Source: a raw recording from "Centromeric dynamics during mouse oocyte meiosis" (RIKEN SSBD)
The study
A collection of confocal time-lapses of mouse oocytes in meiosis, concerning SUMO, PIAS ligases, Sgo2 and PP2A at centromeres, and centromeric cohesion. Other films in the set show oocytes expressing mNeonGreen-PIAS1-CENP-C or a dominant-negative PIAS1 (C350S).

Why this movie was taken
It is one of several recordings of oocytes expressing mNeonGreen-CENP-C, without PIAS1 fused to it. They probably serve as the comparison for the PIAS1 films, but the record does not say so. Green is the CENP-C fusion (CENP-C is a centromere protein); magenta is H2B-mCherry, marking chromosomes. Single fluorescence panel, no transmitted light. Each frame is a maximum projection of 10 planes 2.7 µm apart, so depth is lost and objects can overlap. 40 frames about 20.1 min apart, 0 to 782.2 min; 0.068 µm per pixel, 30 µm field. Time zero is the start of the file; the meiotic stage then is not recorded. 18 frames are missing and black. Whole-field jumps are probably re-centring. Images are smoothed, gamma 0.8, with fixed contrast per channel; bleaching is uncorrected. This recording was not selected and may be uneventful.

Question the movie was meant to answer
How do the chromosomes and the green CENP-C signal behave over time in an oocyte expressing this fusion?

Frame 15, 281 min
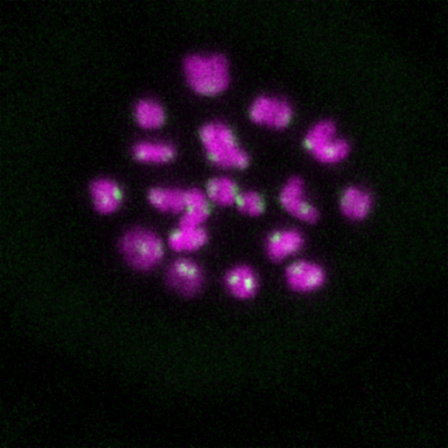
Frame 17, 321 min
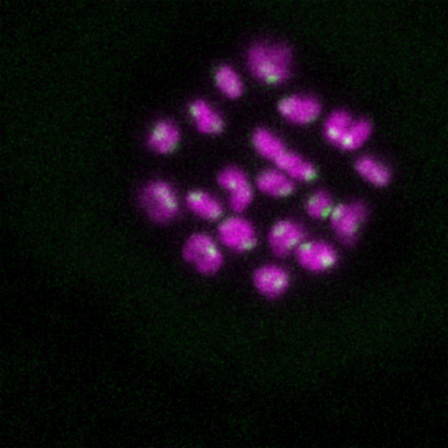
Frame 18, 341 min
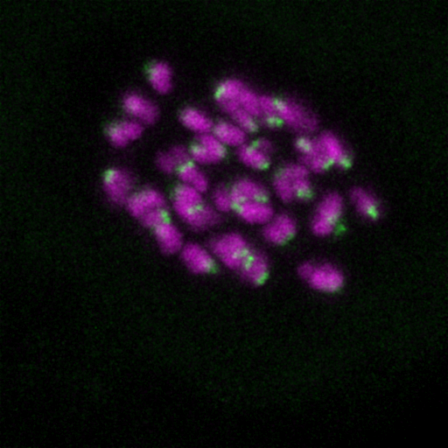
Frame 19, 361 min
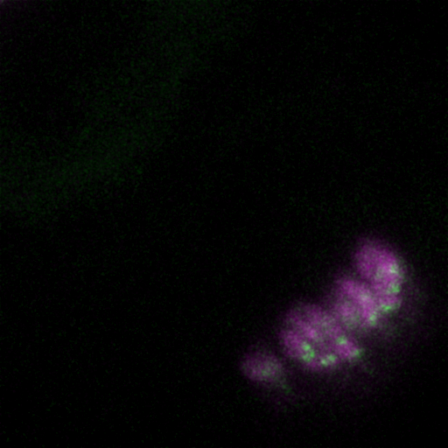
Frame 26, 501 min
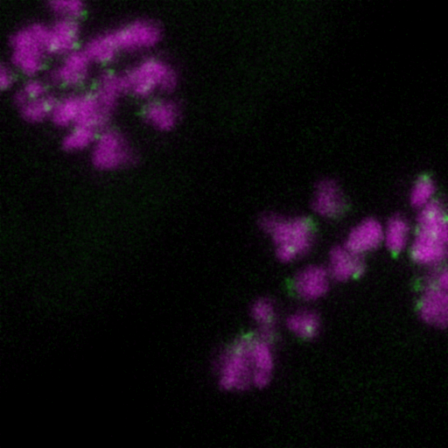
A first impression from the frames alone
CENP-C fusion transiently coats whole chromatin, then withdraws to centromeric foci. Seen: CENP-C stays at discrete centromeric foci through 341 min. At 361 min it also covers the chromatin diffusely, it is strongest around 381-401 min, and it is mostly back to foci at 421 min. The earlier notes estimate a five- to eightfold rise relative to H2B. Bleaching can only lower a signal, so it cannot explain a rise that then reverses. Crowding of foci may contribute, but the chromatin is still compact at 421 min without the coat. Knowledge: Cdk1 activity falls at anaphase I and recovers before meiosis II, and CENP-C has DNA- and nucleosome-binding regions. Inference: low Cdk1 or raised phosphatase activity may expose a general chromatin-binding mode, or overexpression may exaggerate a small normal pool. The notes say two sibling oocytes do the same, so it is unlikely to be peculiar to this cell.

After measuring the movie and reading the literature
Tagged centromere protein briefly coats separating egg chromosomes
In three of three filmed mouse eggs that divided while expressing a fluorescent version of the centromere protein CENP-C, the protein temporarily spread over the chromosomes as they separated in the first meiotic division and then returned mostly to dots; why it does so was not tested.

The cause is untested: no movie here has a Cdk1 reporter, an inhibitor, endogenous CENP-C or mNeonGreen alone at anaphase. What follows is a firm description with an inferred mechanism.

CENP-C marks centromeres, and through meiosis I the tagged protein appears as dots. In 3 of 3 CENP-C oocytes that divided, it also covers the chromosomes as homologues separate, then returns mostly to dots. In the main movie green relative to H2B away from foci rises from 0.075 to 0.35-0.47 and falls to 0.115 by 421 min. L16 is the best replicate: 0.155, then 0.605-0.653 for five consecutive frames, then 0.224. L8 has one frame, at 0.822. The single non-dividing oocyte, L17, shows no late coat.

Could projection have made it? In part. Maximum projection stacks dots and blur on compact chromosomes, and compact metaphase II plates reach 0.12-0.17 in main. Against them the excess is about two- to fourfold. L16's first coated frame shows separate chromosomes, each coated, which blur alone does not explain. Smoothing cannot create a rise that reverses, but raw planes are needed. Bleed-through, gain and duplicated frames do not explain it. Some measurements do not help: green-H2B correlation is as high in a compact uncoated frame, integrated green in L16 hardly rises while H2B in view halves, and foci contrast falls there, so some exchange from centromeres is possible.

The first reader missed a second window. In 2 of 2 oocytes filmed across nuclear breakdown, the fusion goes from foci with little coat to strongly coated chromosomes, then fades over one to three hours. mNeonGreen-PIAS1(dn) shows no coat then, in 1 of 1.

Both windows flank high Cdk1 activity. Cyclin B1 is lowest just after anaphase I onset in mouse oocytes, and Cdk1 phosphorylation favours CENP-C binding to CENP-A nucleosomes. I infer that under-phosphorylated fusion binds chromatin generally, at about even odds. Two results count against a simple version: the intact nucleus, with low Cdk1 expected, lacks the coat, and PIAS1-CENP-C shows none in its compact post-anaphase frames, though it is dim and earlier frames are black.

The probable source paper, Ding et al. 2018, was not readable and is known by citation. The nearest opened work filmed mNeonGreen-CENP-C in mouse oocytes; the passages read describe kinetochores only and its videos were not seen. Repo-Man loads onto bulk chromatin at anaphase, so the kind of event is known. What is left as new is this fusion doing so in a mouse oocyte. Whether endogenous CENP-C does is open.

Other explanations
1. Crowding, projection and out-of-focus blur of foci on compact chromatin. Supports: compact plates reach 0.12-0.17 in main and 0.15-0.19 in L16. Against: excess remains about 2 to 4-fold in main and 3 to 4-fold in L16, L8 plates stay at 0.075, and L16 frame 34 shows separately resolved coated chromosomes at 0.605. As the whole explanation 0.06.
2. Stickiness of mNeonGreen or of any fusion. Against: mNeonGreen-PIAS1(dn) shows no coat after nuclear breakdown in 1 of 1 (ratio -0.03, L34 frame 5). Untested at anaphase; no mNeonGreen-only film. About 0.1.
3. SUMO/PIAS-dependent recruitment. No SUMO film opened; no direct evidence either way. The negative PIAS1-CENP-C film could fit or not, being dim and missing frames. About 0.15.
4. Redistribution from centromeres. Supports: foci contrast falls in L16 (82 to 32-55) and in main frame 19 (71.9 to 38.7), and integrated green in L16 barely rises. Against: foci recover to 68.7 in main frame 21 during the coat, and total green/H2B about doubles in both (0.25 to 0.58-0.67; 0.35 to 0.65-0.77). Partial exchange is possible and the cytoplasmic pool was not measurable. As the sole source 0.1.
5. Exposure, gain or display change. Against: empty-field green does not rise, contrast is fixed per movie, and it recurs at division in other cells. 0.02.

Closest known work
Nearest in probe and cell: PMC13679647 (opened in passages): mNeonGreen-CENP-C from injected mRNA in mouse oocytes, filmed from nuclear breakdown to metaphase II with an mNeonGreen-only control. The passages read report kinetochore localisation and no anaphase coat; its videos were not seen and may show it.
Nearest in behaviour: PMC3480639 (opened in passages): Repo-Man moves abruptly to bulk chromatin at anaphase onset after dephosphorylation. Different protein, mitotic cells.
Nearest in mechanism: PMC8942963 (opened in passages): chicken DT40 CENP-C is mobile in interphase and immobile in mitosis; Cdk1 phosphorylation favours CENP-A-nucleosome binding. FRAP of centromeres; the passages read report no chromosome-wide coat and no oocytes.
PMC5839545 (opened in passages): CENP-C outside centromeres in interphase human nucleoplasm; soluble, not a coat.
PMC6168559 (opened in passages): Cdk1 timing at meiosis I exit; the passages read do not concern CENP-C.
PMC9194678 (opened in passages): PML with SUMO around oocyte chromosomes; not CENP-C.
PMC4703885 (abstract only): Cdk1-controlled Repo-Man switch.
LEFT AS NEW: only the description of a transient chromosome-wide coat of an expressed CENP-C fusion in mouse oocytes, after nuclear breakdown and at anaphase/telophase I. No source read describes it, but the probable source paper was unread.

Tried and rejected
Whole-mask 25th percentile of green/H2B: same result but inflated by crowded foci, so replaced. Green-H2B correlation and edge profile as proof of a coat: rejected, compact metaphase II frames without a coat score as high. Cytoplasmic depletion as the source: inconclusive, background depends on position in the oocyte. Whole-field green also roughly doubles at nuclear breakdown in L16 and L17, but maximum projections do not conserve signal, so no source was inferred. Absence in PIAS1-CENP-C as proof that PIAS1 blocks the coat: rejected, dim and frames 18-21 missing. PIAS1(dn) as an anaphase control: rejected, no division in the frames viewed. Bleed-through, gain change and duplicated frames: rejected.

